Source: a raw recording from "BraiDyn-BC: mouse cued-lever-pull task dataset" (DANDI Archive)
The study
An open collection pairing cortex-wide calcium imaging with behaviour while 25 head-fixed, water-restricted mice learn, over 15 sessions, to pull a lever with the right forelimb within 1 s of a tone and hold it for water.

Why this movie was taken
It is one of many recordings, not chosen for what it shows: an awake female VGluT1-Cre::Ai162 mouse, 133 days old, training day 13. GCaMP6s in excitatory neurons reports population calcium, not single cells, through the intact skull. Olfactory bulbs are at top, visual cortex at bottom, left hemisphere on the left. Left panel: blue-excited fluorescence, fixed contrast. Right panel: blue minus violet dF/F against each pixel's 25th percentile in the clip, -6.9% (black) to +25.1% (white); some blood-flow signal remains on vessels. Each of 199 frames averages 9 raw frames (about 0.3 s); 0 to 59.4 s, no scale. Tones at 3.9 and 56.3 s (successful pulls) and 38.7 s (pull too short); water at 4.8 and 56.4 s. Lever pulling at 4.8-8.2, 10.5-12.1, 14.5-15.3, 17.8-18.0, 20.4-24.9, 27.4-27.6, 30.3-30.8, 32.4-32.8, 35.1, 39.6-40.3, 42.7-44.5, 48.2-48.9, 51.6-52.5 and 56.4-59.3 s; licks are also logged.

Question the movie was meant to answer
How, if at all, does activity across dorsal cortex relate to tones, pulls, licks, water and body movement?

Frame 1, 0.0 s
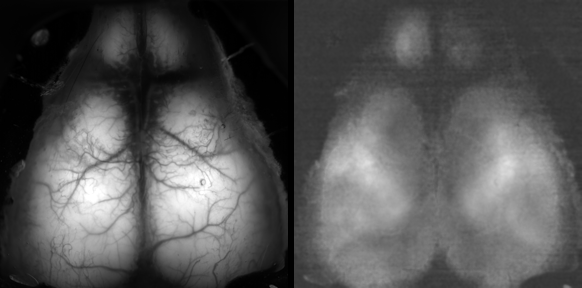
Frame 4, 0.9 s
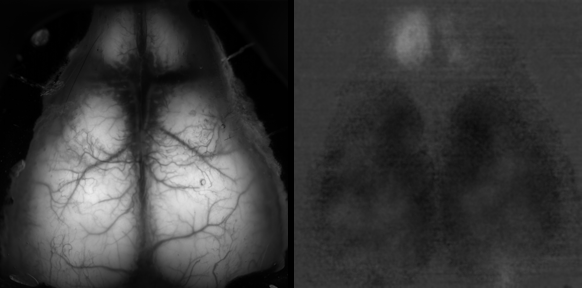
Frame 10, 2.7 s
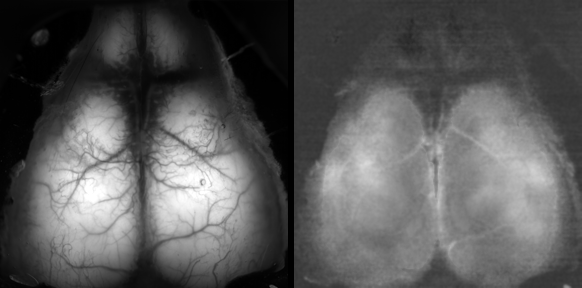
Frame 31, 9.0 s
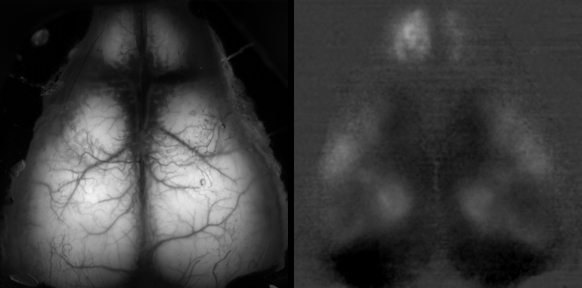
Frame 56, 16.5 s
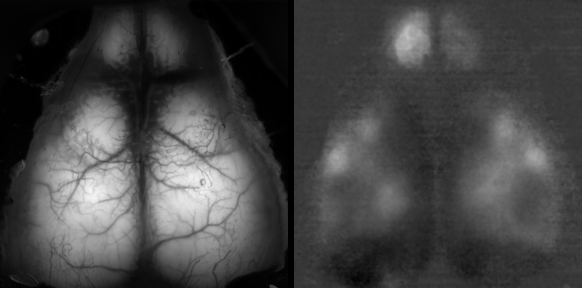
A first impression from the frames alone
Left olfactory bulb swings strongly, out of step with cortex and with little right-side partner. Seen: the left bulb is bright as cortex quiets (0.9, 9.0, 33.9, 45.9, 54.3 s), and dark at 27.0 and 56.1-57.3 s. At 57.3 s it is deeply low while limb cortex is strongly active, which a shared diffuse artefact would not give. Known: the bulb is driven by nasal airflow, and airflow can alternate between nostrils. Inference: post-movement sniffing through a more open left nostril, or top-down drive; residual blood signal remains possible. Equal bulbs in the mouse's day 7 recording argue against a fixed optical cause.

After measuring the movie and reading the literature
One olfactory bulb much quieter in one recording
In one minute of recording from an awake mouse, the right smell-processing bulb changed only about 0.4 times as much as the left, a gap of that size seen in 1 of 5 awake movies and not in the same mouse eight days earlier; the cause is untested, because neither breathing nor nostril airflow was available.

The cause could not be tested: no nostril airflow, breathing record, occlusion, direct violet frames or rest-of-session data were available. What follows separates what was seen from what is guessed.

Seen: in this one-minute clip the right bulb's swings are 0.39 of the left's in raw blue light (95% interval 0.34-0.45), in 4 of 4 mirror quadrants and 4 of 4 time windows. A gap this large occurs in 1 of 5 awake movies. The same mouse eight days earlier had equal bulbs (1.02); two other mice were near equal (1.01, 1.11) and one was mildly right-dominant (1.32), so some imbalance is ordinary. Five days later, under anaesthesia, the right bulb rose to 9.7%, so its low activity was not permanent.

The timing claim needs correction. The left bulb follows cortex about 0.9 s later (r 0.74); a 0.6-0.9 s lag appears in 4 of 5 awake movies. Brightness as cortex quiets is largely that delay. The right bulb, however, peaks at 0.3 s and leads the left. Its part not explained by the left follows cortex at r 0.53, so scattered cortical light may contribute, and the true right-bulb signal may be smaller still.

Could handling of the data make this? Subtraction, baseline and damping cannot, since raw blue shows it. Averaging nine frames hides fast breathing, and can alias it, but three times more averaging barely changes the ratio (0.37). Taking one minute could well mislead about duration: the result describes a minute, not a day. Damping does produce apparent left dominance in the corrected panels of mice 60 and 61.

Guessed: less air through the right nostril. In awake mice, plugging one nostril reversibly lowers calcium in that side's bulb only (PMC13116878, opened). What is new here is an unprovoked asymmetry in one mouse. A bulb-confined apparent 1.4 Hz rhythm under anaesthesia, unrelated to motion, looks like breathing and is larger on the right, but its true frequency is unknown.

Against it: under anaesthesia the slow bulb levels swap sides while that rhythm's side ratio is steady; the right bulb is not simply a scaled left; and no alternation was seen in the awake minute. Central drive or local nasal inflammation remain open. A haze on the right is unlikely, not excluded, and small residual motion correlates with the left trace (r 0.61), though equally on day 7, where the bulbs match.

Next: L/R ratio over whole and neighbouring sessions in raw blue and violet, with breathing-band power at 30 Hz per bulb.

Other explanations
1. Side-specific central or feedback drive, about 20%. For: slow, separate L and R swings under anaesthesia. Against: rapid awake right signal is also reduced. Needs: airflow recording with one side's feedback blocked; not available.
2. Right epithelium, mucus, rhinitis or one-sided odour, about 20%; not separable from airflow here. For: one side, one of three sessions.
3. Optical, focus, window or illumination change, about 7%. Against: similar brightness, motion SD 0.044 px, bright fixed object SD 0.18% and unrelated to the bulbs. For: haze adding constant light could lower fractional change; anatomical sharpness was judged by eye only. Residual vertical motion does correlate with the left trace (r 0.61), as on day 7 (0.62) where the bulbs are equal.
4. Blood-flow residue, about 5%. Estimated violet change is 0.62% left and 0.55% right, shared (r 0.84), and r -0.11 with the left trace. Violet was inferred by subtraction, and right-bulb damping (slope 0.82) makes the right estimate less sure.
5. Display or damping, excluded as the cause in the main movie by raw blue. It does distort others: mice 60 and 61 look left-dominant when corrected (indices 0.19, 0.15) but not in raw blue (-0.01, -0.14).
6. Unusual single minute, about 3% as sole account; any explanation is limited by one minute per session.

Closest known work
NEAREST, opened: PMC13116878. In awake mice, plugging one nostril reversibly lowered basal calcium in the same-side bulb, with the other unchanged (6 and 3 mice). Same: one-sided, reversible, awake calcium signal. Differs: imposed plug, basal Twitch-2B level. Left as new: an unprovoked asymmetry in movement-following swings, present in one session and absent in another, in one mouse.
PMC3610170 (opened): awake bulb output calcium fluctuates globally and follows sniff timing; odour trials, no side comparison found.
PMC8007577 (opened): olfactory LFP drive by breathing depends on state in rats; no side comparison found.
PMC5849312 (opened): left-right clock-gene differences in rat nasal mucosa; no bulb activity.
PMC5053491 (abstract only): human nasal cycle.
PMC7378796 (abstract only): sniff-locking depends on brain state.

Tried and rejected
Permanent optical or anatomical difference (equal on day 7). Subtraction or damping as cause (present in raw blue). Averaging as cause: three times more averaging leaves R/L at 0.37 vs 0.39, and day 7 at 1.02. ROI placement (4 of 4 mirror quadrants). Antiphase with cortex (lag fits better). Complete silence of the right bulb: not established either way, since the residual may include cortical light. White noise driving the right-bulb rise near 53 s under anaesthesia: two presentations only, and cortex rises too. Literature searches returned no spontaneous mouse bulb dominance; the search reaches only titles and abstracts of open papers.

